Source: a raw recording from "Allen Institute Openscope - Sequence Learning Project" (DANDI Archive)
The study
Head-fixed mice on a running wheel passively watch three 2 s greyscale natural movie clips (A, B, C) while two-photon imaging records visual cortical areas, before, during and after training on the fixed sequence A-B-C. This is one recording of many, not chosen for its content; it may be uneventful.

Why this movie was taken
It samples the random-order block after 500 A-B-C repeats (1 earlier training session). Awake mouse 688425, female, 146 days, Cux2-CreERT2;Camk2a-tTA;Ai93; V1, 180 µm deep, 63 min into the session. GCaMP6f in upper-layer excitatory neurons brightens when a cell fires. Left: fluorescence, fixed contrast. Right: same field as dF/F against each pixel's clip median, black 0%, white +75%, extra smoothing; flickering speckle is noise. One plane; 142 frames, 0-59.32 s, about 0.42 s apart, each averaging 4 raw frames, so fast events blur. Pixel 1.21 µm. Motion-corrected by the authors; no bleaching correction by the preparers. Onsets (s): A -1.2, 8.8, 20.8, 22.8, 30.8, 36.8, 38.8, 42.8; B 6.8, 14.8, 32.8, 40.8, 44.8, 50.8; C 4.8, 10.8, 16.8, 28.8, 34.8, 46.8, 54.9, 56.9, 58.9; grey 0.8, 2.8, 12.8, 18.8, 24.8, 26.8, 48.8, 52.9. Running (cm/s, 3 s means): 22 21 23 27 26 31 28 23 10 27 17 23 27 7 20 9 2 7 29 31.

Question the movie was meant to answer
Which cells change in brightness, when, and does any change relate to clip, grey screen or running?

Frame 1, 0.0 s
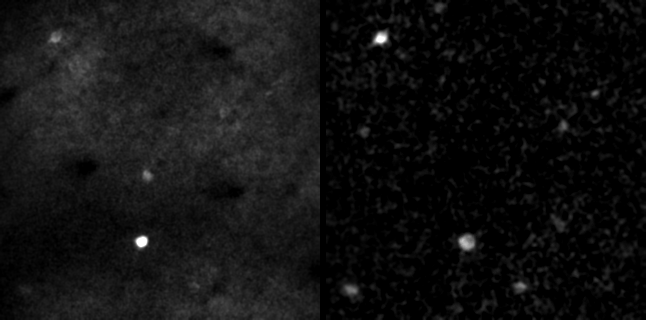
The system is a patch of upper-layer (layer 2/3) excitatory neurons in the primary visual cortex of an awake, running mouse. These cells receive visual drive, largely via layer 4, along with local recurrent, inhibitory and top-down or locomotion-related input, and in mouse V1 they typically fire sparsely. Spikes open voltage-gated calcium channels, and GCaMP6f reports the calcium rise in the soma, outlasting the spikes by a few hundred milliseconds or more. The diffuse glow between cells is probably neuropil, and the dark patches are probably blood vessels, which lack indicator. After 500 A-B-C repeats, the random-order block can test whether responses follow the clip itself, its sequence context or the animal's running.

Right now, 1.2 s into clip A and with running near 22 cm/s, activity is sparse. One neuron near a corner of the field is far above its own median, and a few others are modestly raised, including the brightest soma. Its neighbour is visible in raw fluorescence but absent from dF/F, so it sits near its usual level; resting brightness, which also depends on expression, is not firing. The close-up tissue beyond the one active cell shows only noise-level flicker. A single frame cannot tell clip-driven from running-related or spontaneous firing.

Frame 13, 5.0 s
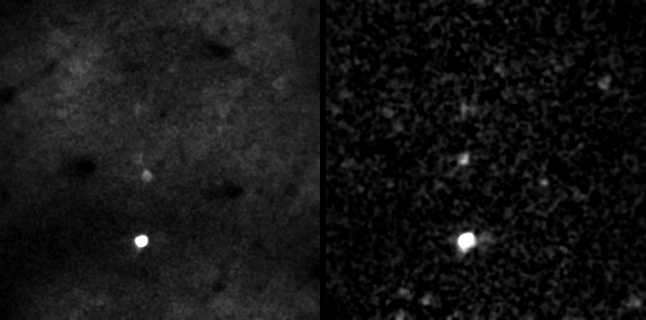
The corner neuron's calcium transient ends: it is still clear at 0.8 s, as clip A gives way to grey, and gone by 1.7 s, as expected once spiking stops and GCaMP6f releases calcium. The brightest soma does something different. It falls toward its median until 1.7 s, then rises sharply by 2.5 s, with signal extending into short processes, probably proximal dendrites, and stays high. This rise began on an unchanged grey screen with running steady near 21-22 cm/s, so neither clip onset nor a clear speed change explains it. Ongoing or recurrent drive is likely, and the sustained level suggests repeated firing.

At 5.0 s, about 0.2 s into clip C, a few other cells brighten, including one just above the dimmer soma, and the surrounding tissue rises slightly. This timing would fit an early visual response with neuropil input, but a small tissue shift could also contribute, and one C onset cannot establish tuning.

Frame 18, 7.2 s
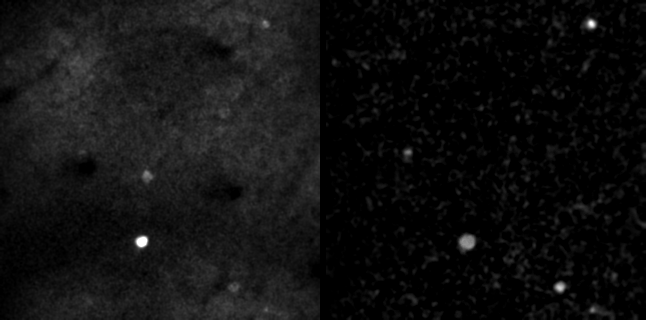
Different neurons take brief turns firing as clip C plays. The cell just above the dimmer soma peaks at 5.5 s, about 0.7 s after C began, and is gone by 6.3 s, while its neighbour stays steady; that makes a tissue shift a weaker explanation for its rise. A second cell flashes at 5.9 s, and a third, near the brightest soma, at 6.3 s. Such staggered, sparse transients would fit neurons tuned to different moments of the movie, but spontaneous firing could look the same in one showing.

The brightest soma fades gradually over about 2 s, slower than GCaMP6f usually decays after a few spikes, so its firing probably tapers rather than stopping abruptly. It does not rebound as B starts at 6.8 s. One neuron in the far upper corner is already rising around 6.7 s, too early for B to be the likely cause; another, in the lower part of the field, brightens by 7.2 s, a plausible B response. Running holds near 21-23 cm/s, so it offers no obvious trigger.

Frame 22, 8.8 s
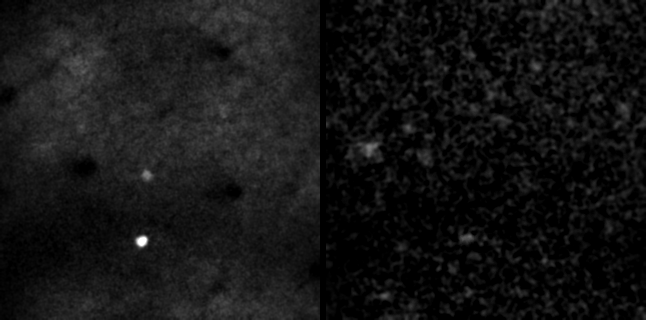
Clip B is accompanied by another relay of brief firing, strongest in the middle of the clip and nearly spent by its last half second. The two cells active at 7.2 s are nearly silent by 7.6 s, when four others light up: a strong one near the lower corner, one toward the side of the upper field, and a weaker pair. The strong cell appears as a ring because GCaMP6f fills its cytoplasm but is largely excluded from the nucleus. It dims at 8.0 s and is almost gone by 8.4 s, fitting a short burst followed by calcium clearance. Another upper cell takes over weakly at 8.0 s.

This turnover would suit neurons tuned to different moments of B, though later B showings must confirm it. Running averages about 23 cm/s, offering no clear trigger. The brightest soma finishes its slow decline, nearing its median. By 8.8 s, as A begins, few somata are active, but the diffuse signal, probably neuropil, rises briefly about as much as it did when C began at 4.8 s. That is too early to credit to A, so late B or ongoing input is likelier.

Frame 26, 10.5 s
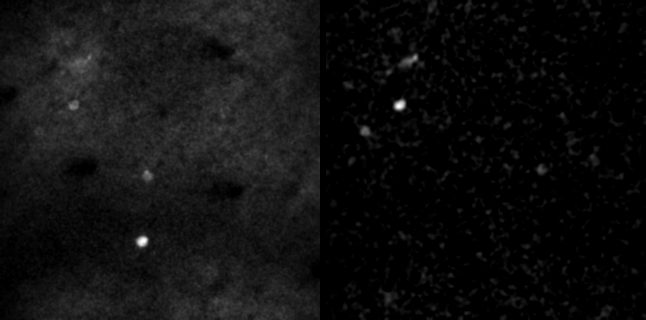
A few neurons fire in turn during clip A, and the strongest comes late. An upper cell brightens weakly at 9.3 s, and small signals low in the field at 9.7 s fade within about one frame. Another neuron also rises at 9.7 s but stays modestly elevated to 10.5 s, so it probably keeps firing. Nearby, a soma silent at 10.1 s is strongly bright by 10.5 s, 1.7 s into A. Its jump within one frame suggests a burst, and its ring shape supports a neuron with cytoplasmic GCaMP6f. The elongated signal above it may be a dendrite, though no link to that soma is visible.

This late firing could follow a particular moment of A, but running also rises to about 27 cm/s on average. The corner neuron, so strong late in the first A, shows only a weak rise of about 20% at 10.1 s, 1.3 s into this one, so any response it has to A varies greatly in size. The diffuse rise at 8.8 s fades by 9.3 s, giving no sign of sustained neuropil drive.

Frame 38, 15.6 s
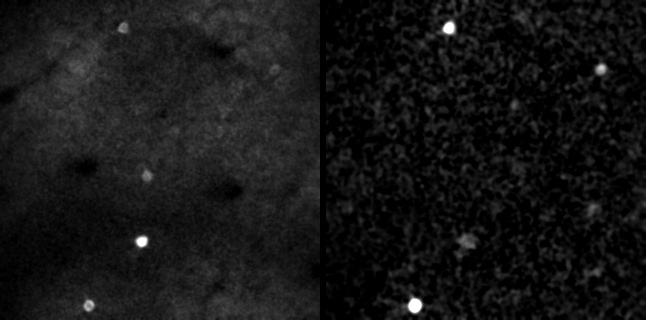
Clip timing now looks like a real driver of this network. The neuron just above the dimmer soma fires again at 11.4 s, 0.6 s into C, close to its 0.7 s delay in the earlier C showing. A strong ring-shaped cell near the lower corner and an upper cell light up at 15.6 s, 0.8 s into B, and a third cell toward the side of the upper field rises with them. All three were active at the same delay in the previous B, the upper cell more weakly. Two repeats in random order suggest locking to a moment in each clip, though they cannot prove it.

The diffuse signal, probably neuropil, rises during C, falls by 13.0 s as grey begins, and returns in B. Running averages 26 cm/s across the grey, so locomotion alone does not sustain it.

The brightest soma again rises during grey, by 13.9 s, spreads into short processes by 14.7 s, and weakens in B. I earlier favoured ongoing drive; an offset or grey-screen response now deserves equal weight. One lower neuron also flashes at 13.9 s, so grey is not silent.

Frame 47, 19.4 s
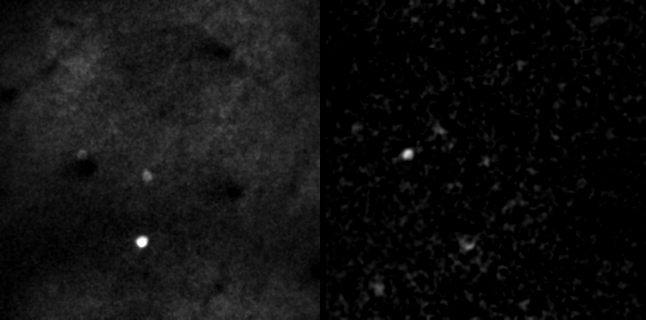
Clip C again recruits its neurons, and the network quiets between clips. The lower-corner B neuron is still bright at 16.0 s while its upper partner dims, and both have largely faded by 16.4 s, as a few other cells fire in their place; nearly all are silent by 16.8 s, as C starts. At 17.2 s, 0.4 s into C, the neuron just above the dimmer soma fires strongly for the third C in a row. It is dimming at 17.7 s, when a close neighbour joins in, which strengthens the case for tuning to that part of the clip. A cell near the upper edge peaks at 18.1 s.

A neuron beside a blood vessel fires by 18.5 s, before the grey, and is still bright at 19.4 s, so grey onset did not start it.

The diffuse signal, probably neuropil, dips at 16.8 s, recovers during C and falls again in grey while running still averages about 28 cm/s, favouring visual drive. The brightest soma stays near its median through C, then rises faintly 0.6 s into grey. This would fit an offset or grey response, but its rim-like signal could also reflect a slight tissue shift.

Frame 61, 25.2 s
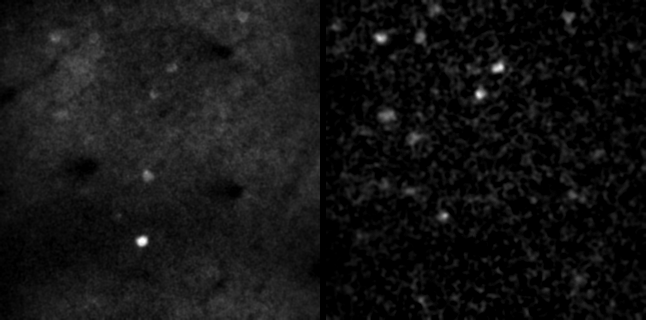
The network now shows its best evidence for clip A tuning, because A plays twice in a row and recruits the same neurons in both. The corner neuron that was bright in the first A, one below it and a weaker cell across the field are active by 22.3 s, 1.5 s into the first A. They are active again by 24.0-24.4 s, 1.2-1.6 s into the second, when the corner neuron is stronger and its signal extends into a probable dendrite. It is quiet at 23.1 s, early in A, so it probably follows a later part of the clip.

The brightest soma surges at 19.8 s, 1.0 s into grey, with signal along a long thin process by 20.2 s, then decays through A. This third grey-period rise strengthens a grey-related or delayed offset response and makes the faint rim at 19.4 s a likely beginning, not just a shift.

As A gives way to grey at 24.8 s, several different cells brighten, led by one in the upper middle of the field, and more join at 25.2 s as the corner neuron fades. The first probably follow the end of A, while the later ones could be an offset response; mean running drops from 23 to 10 cm/s around then, so slowing cannot be excluded.

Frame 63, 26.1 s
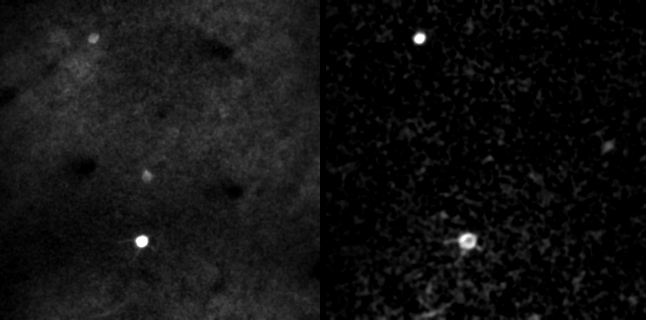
The brightest soma fires strongly for a fourth time in grey, near its median at 25.7 s but surging by 26.1 s, 1.3 s after grey began, with signal in its probable proximal dendrites. Earlier surges became clear about 1.0-1.7 s into grey, after either A or C. It did not surge at direct clip-to-clip changes, so a delayed response to grey now looks more likely than an offset response to one clip. Mean running is only about 10 cm/s here, against 21-28 cm/s before the earlier surges, so fast running is probably not required.

Most cells active at 25.2 s fade by 25.7 s, suggesting brief firing around the end of A. One upper neuron, weak at 25.2 s, instead jumps at 25.7 s and stays bright at 26.1 s, before the soma surges. Its cause is unclear: grey, slowing and spontaneous firing all remain possible. A faint streak low in the field appears together with the surge, close to where the thin process ran in the surge at 20.2 s, so it may be a more distant dendrite of the same neuron.

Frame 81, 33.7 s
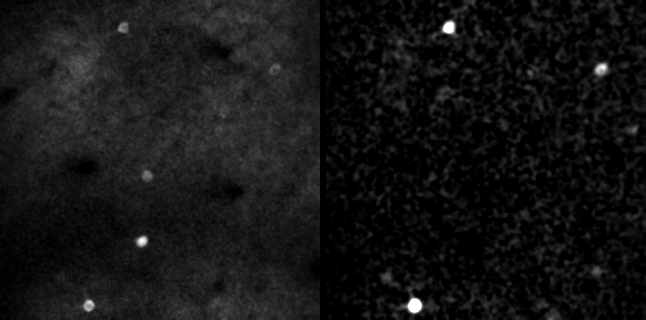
The network gives its clearest evidence yet for clip tuning: the B-locked pair, near the lower corner and in the upper part of the field, fires again at 33.7 s, 0.9 s into B, together with the third upper cell that joined it in both earlier Bs. B has now followed C, grey and A, so these neurons probably follow a moment of B rather than needing the trained A-B transition. The diffuse signal, probably neuropil, rises again.

C again recruits the neuron just above the dimmer soma, which fires strongly at 29.4 s, 0.6 s in, for the fourth C in a row. A cell at the upper edge peaks at 29.9 s, and a late group at 30.3 s includes one near the brightest soma that also fired late in the first C. The neuron beside a vessel is brightest at 30.7 s, before A begins, so it follows late C. By 32.4 s, 1.6 s into A, however, the late-A group has shown only weak rises, so its responses vary between showings.

The brightest soma is already declining during the long grey and nears its median by 31.1 s. Calcium thus falls before C starts, even as mean running recovers to 27 cm/s, so its firing probably adapts rather than lasting throughout grey.

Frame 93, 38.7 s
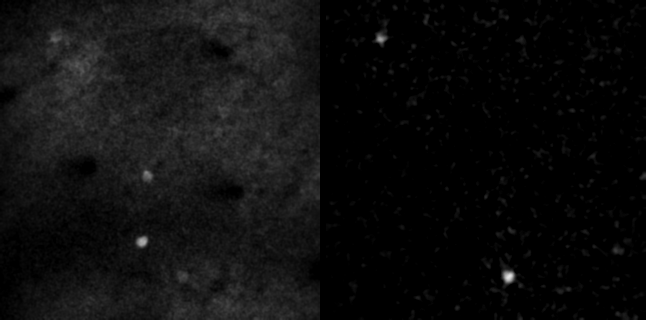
The network again hands firing from one small set of neurons to another as B gives way to C and then A, with no grey between. The B-locked pair is dim by 34.5 s. At 35.3 s, 0.5 s into C, the neuron just above the dimmer soma fires clearly again, for the fifth C in a row, alongside a stronger ring-shaped upper cell. The upper-edge neuron of the previous C returns at 35.8 s, 1.0 s in, and a second neuron near that edge is bright at 35.8-36.2 s.

The cell beside a vessel rises at 36.6 s, before A, and peaks at 37.0 s. It did the same at the previous C-to-A change and after the C that led into grey, so it probably follows late C. The corner neuron is active from 37.4 s, peaks at 38.3 s and dims at 38.7 s, repeating its late-A response; a lower cell that also fired at the end of an earlier A joins it at 38.7 s.

The brightest soma sinks well below its median, without grey to drive it. Diffuse signal, probably neuropil, drops by 38.7 s as A ends, although imminent slowing could contribute; the dimmer soma stays steady, which makes a focal shift less likely.

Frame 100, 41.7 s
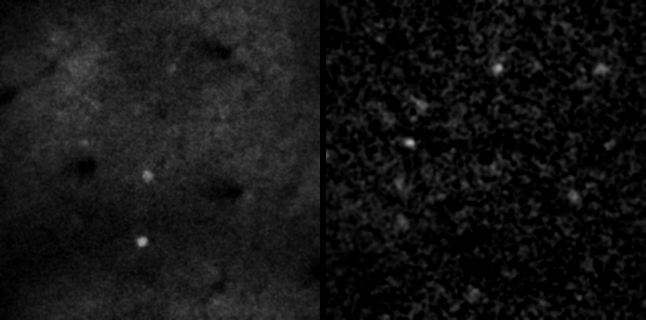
The network gives clip A another repeatable response, while B recruits its cells only weakly. The corner neuron, fading from the previous A at 39.1 s, fires again by 39.5 s, 0.7 s into the new A, and is very bright at 40.4 s, joined by a nearby cell and a strong one across the field. It is the same neuron that fired late in three earlier As, so its preference for the later part of A gains weight, although the delay is loose. It is nearly clear by 41.7 s.

As B starts, an upper-middle neuron is already rising at 40.8 s, too early to credit to B, and peaks at 41.2 s; it also lit up as an earlier A ended, at 24.8 s. By 41.7 s, 0.9 s into B, neither member of the B-locked pair responds clearly, and the third B cell shows only a modest rise at 41.2-41.7 s. Mean running is only about 7 cm/s, and locomotion often raises V1 gain, so slowing could contribute, but so could trial-to-trial variability. A cell beside a vessel brightens instead. Diffuse signal, probably neuropil, nevertheless recovers, which favours visual drive over running. The brightest soma keeps dimming without grey.

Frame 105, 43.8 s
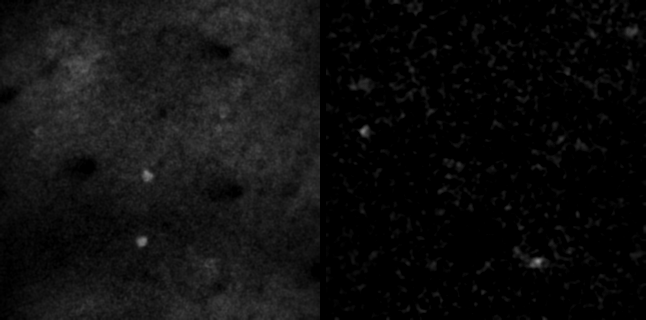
The network finishes clip B with a burst of sparse firing, then falls quiet as A begins. At 42.1 s, 1.3 s into B, several upper neurons are active together. By 42.5 s most have dimmed, while a cell near the upper corner and another across the field light up, a handover that fits different preferred moments of B. The lower-corner member of the B-locked pair gives no clear response to the end of the clip, so after three strong responses it has missed one showing.

By 42.9 s nearly all these cells are silent and the diffuse signal, probably neuropil, falls and stays low 1 s into A. Running recovers to about 20 cm/s on average, so locomotion is not simply raising it. Weaker visual drive at this point or inhibition could explain the drop, but a focal shift as running resumes is also possible.

A lower neuron fires at 43.3 s, 0.5 s into A, with signal still there at 43.8 s, when a cell across the field joins in. The late-A group is not yet testable.

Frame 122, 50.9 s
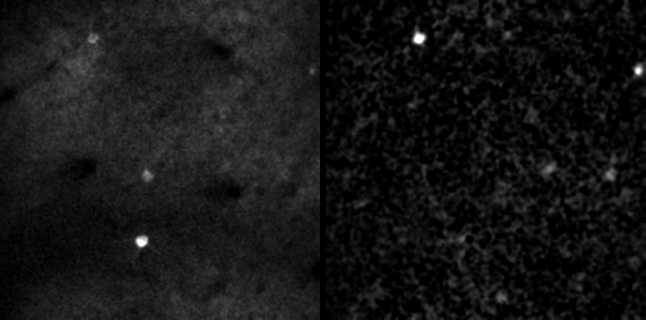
The B-locked pair fires strongly again, so its silence in the previous B was a single miss. It is silent at 45.0 s; at 45.4 s, 0.6 s into B, the lower-corner neuron and its upper partner are both very bright, with calcium in the partner's probable dendrites. Both stay high at 45.8 s, and the third B cell peaks at 46.3 s as the lower-corner cell dims. This B follows A, so the trained transition does not silence the pair. The preceding A gave almost no late response, not even from the corner neuron.

An upper-middle neuron rises from 46.7 s, before C, and is bright at 47.1 s. The neuron above the dimmer soma answers C only weakly at 47.5 s, the upper-edge C cell fires at 48.0 s, and a cell across the field at 48.4 s.

The brightest soma steps up at 48.4 s, late in C, holds a plateau, then climbs steeply from 50.5 s, 1.7 s into grey. Its dF/F stays faint at 50.9 s because the climb starts from far below its median. Mean running is only 2 cm/s, so running is not required. Diffuse signal, probably neuropil, edges up in this grey, so my earlier link to visual drive was too simple. By 50.9 s, two other cells are strongly active, too soon after B onset to be a B response.

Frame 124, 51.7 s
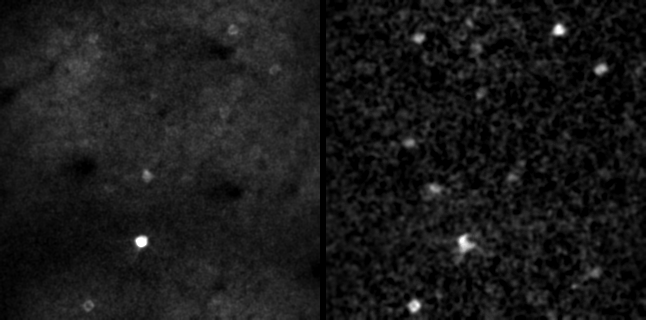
The lower-corner B neuron fires again, but this time without its usual upper partner. It is silent at 51.3 s and bright by 51.7 s, 0.9 s into B, as in earlier showings. The partner stays near baseline; the upper cell bright at 51.7 s is a different neuron that was quiet in every earlier B. The third B cell, toward the side of the upper field, peaks at 51.3 s and has now responded in all six Bs, if weakly in one. Mean running is only about 7 cm/s, as in the failed 40.8 s showing, so slowing alone does not explain that failure; trial-to-trial variability is likelier. The two neurons active at 50.9 s fade in turn, the edge cell first.

The brightest soma reaches the top of its surge at 51.3 s, 0.5 s into B, with calcium signal in its probable proximal dendrites, and those dim by 51.7 s. The climb began before B, late in the grey, so it fits the earlier delayed grey rises better than a response to B, though ongoing drive remains possible. Its lopsided shape at 51.7 s probably includes slight tissue shift.

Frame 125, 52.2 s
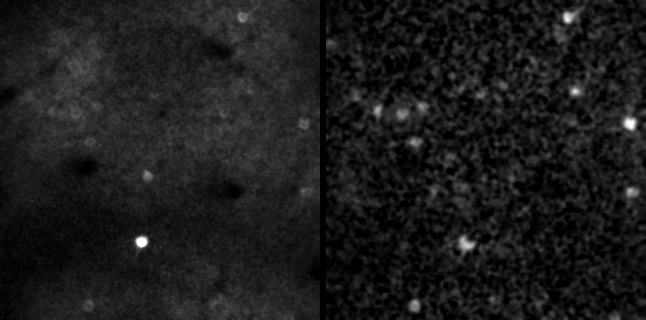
The network passes firing from the early-B neurons to a different set by 1.4 s into B. The upper cell that was bright at 51.7 s is already back near baseline, while the lower-corner B cell is dim but still visible. Its calcium is probably clearing more slowly, or it fired a few later spikes.

In their place, a neuron near the upper edge brightens along with a thin attached process, probably a dendrite. A strong cell at the side of the field, weaker ones above and below it and a small upper-left cluster join in. The upper-edge neuron also fired 1.2-1.6 s into the second B, and a cell above the side neuron fired 1.2-1.3 s into both the second and third Bs, so a later moment of B probably drives part of this set. The strong side cell fired at most weakly in earlier Bs, so its response is less consistent. Mean running is still only about 7 cm/s, so the handover does not need fast running.

The brightest soma stays modestly raised; its persistently uneven dF/F still fits a slight shift of the tissue.

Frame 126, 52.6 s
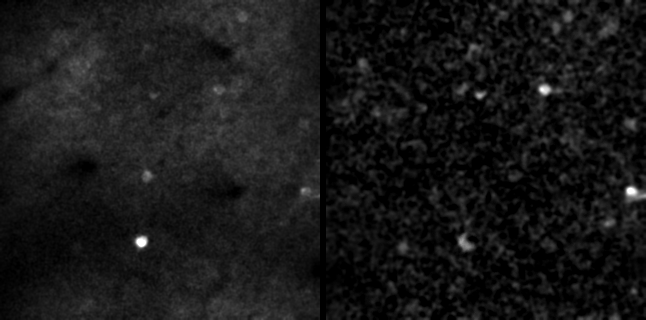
The network hands firing on again in the last part of B, 1.8 s after its onset and before the grey screen, so grey cannot have triggered it. The strong cell at the side of the field drops to a faint trace, while the weaker cell below it, already active at 52.2 s, jumps to become one of the two strongest. Calcium signal now also fills a thin process leading from it, probably a proximal dendrite, which suggests added spikes rather than slow clearance of the earlier ones.

A separate upper neuron, silent at 52.2 s, fires strongly just as a nearby cell goes quiet, and a weaker one lights up beyond it. The upper-edge neuron loses most of its signal, including its process, and the lower-corner B cell is now silent. These falls within about 0.4 s fit short bursts followed by GCaMP6f decay.

Different preferred moments of B could explain the turnover, but spontaneous firing remains possible. The brightest soma stays modestly raised and uneven.

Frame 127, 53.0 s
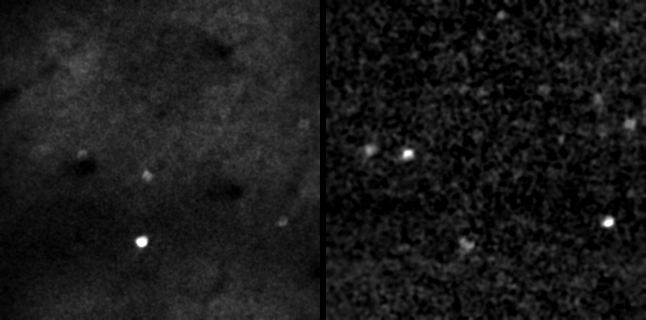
The network hands firing to yet another small set of neurons as clip B ends and grey begins, 0.1 s before this frame. The side-of-field cell and its process, and the strong upper neuron, drop almost to baseline within one frame, so their spiking probably stopped soon after 52.6 s and GCaMP6f released its calcium.

A neuron just below the side cell takes over strongly. It was already faintly raised at 52.6 s, so its rise began before grey. Across the field, the neuron beside a vessel and a weaker neighbour light up from near silence. Since each frame blurs about 0.4 s and visual signals take tens of milliseconds to reach V1, late B drive would fit the timing. Yet both strong neurons have fired mainly at the end of C in this movie and only weakly at the end of any earlier B, so late-B tuning is not established; an early offset response or spontaneous firing remains open.

The brightest soma shows no new surge; its earlier grey-period surges mostly came a second or more after onset, so this is too early to test that link.

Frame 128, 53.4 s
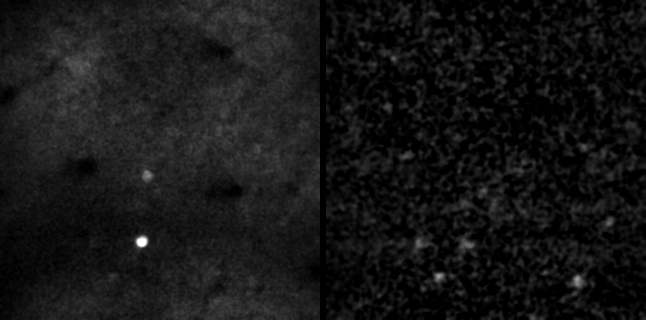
The network quietens 0.5 s into grey as the late-B neurons stop firing. The neuron beside a vessel, strong at 53.0 s, drops to a faint trace, as does the cell below the side neuron, and the vessel cell's weaker neighbour falls into the noise. Losing most of the signal within one frame fits short bursts that ended near the clip change, followed by GCaMP6f releasing its calcium. None of these cells keeps firing into grey, which argues against a sustained grey preference without settling what triggered them.

Three lower neurons rise modestly instead: one beside the brightest soma, one below it and one toward the lower corner. Their low dF/F suggests few spikes. A delayed offset response could explain them, as could spontaneous firing; only the one toward the lower corner was also faintly raised 0.4-0.9 s into an earlier grey.

The brightest soma does not surge; its uneven signal persists, and its usual grey delay has not yet passed.

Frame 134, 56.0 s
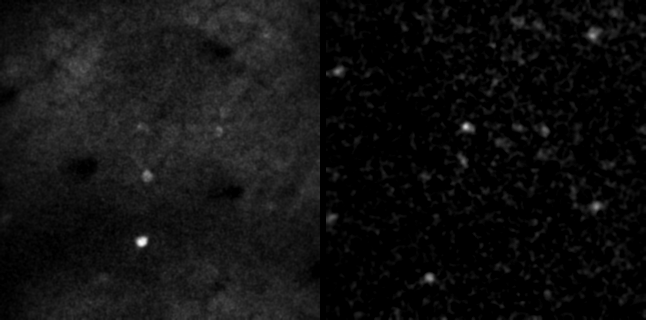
Clip C wakes the network from near silence and again recruits its most repeatable C neuron. In the later grey, activity drains away: the lower-corner cell lingers to 53.9 s, and no strong transient remains at 54.3 or 54.7 s. The neuron just above the dimmer soma is then up by 55.1 s, peaks at 55.5 s, 0.6 s into C, and has largely faded by 56.0 s, close to its earlier delays. Mean running jumps from about 7 to 29 cm/s around here and may raise gain, but this cell also answered C during steadier running, so the clip is the likelier trigger.

Other cells take turns: one at the side flashes only at 55.1 s, several upper cells join at 55.5 s, and a neuron farther above the dimmer soma is strong at 56.0 s. An upper-corner cell stays raised throughout.

The brightest soma does not surge anywhere in this grey, which weakens my grey-response explanation; its surge at 51.3 s may have left it adapted.

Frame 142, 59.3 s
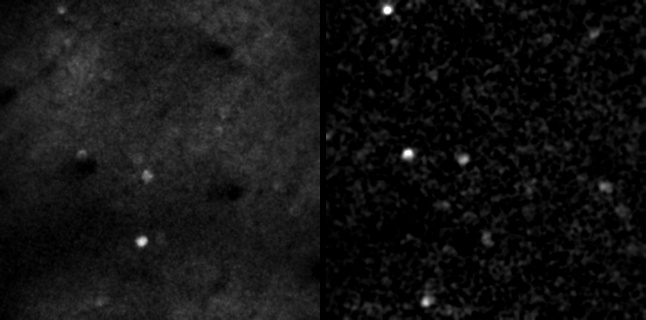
The network gives its clearest case for clip C tuning, because three Cs play in a row and the same small sets of neurons return in order while running stays near 30 cm/s. The neuron above the dimmer soma fires at 57.2 s, is silent at 58.9 s and returns by 59.3 s, 0.3-0.4 s into each repeat; a cell beside the brightest soma and one low in the field rise with it both times. A neuron farther above the dimmer soma and one at the side are active at 56.0 and 58.1 s, 1.1-1.2 s in, and another, near the brightest soma, follows at 56.4 and 58.5 s, late in C.

The neuron beside a vessel is brightest at 56.8 and again at 58.9 s, at the very end of each C and before a response to the next could develop, so it follows late C; this favours late C over early A for the earlier activity of this cell. Its glow lasts into the next clip at 57.2 and 59.3 s. Other strong transients, such as one at 57.6 s, show no clear repeat. The brightest soma stays quiet through these clips, so the cause of its surges remains unresolved.

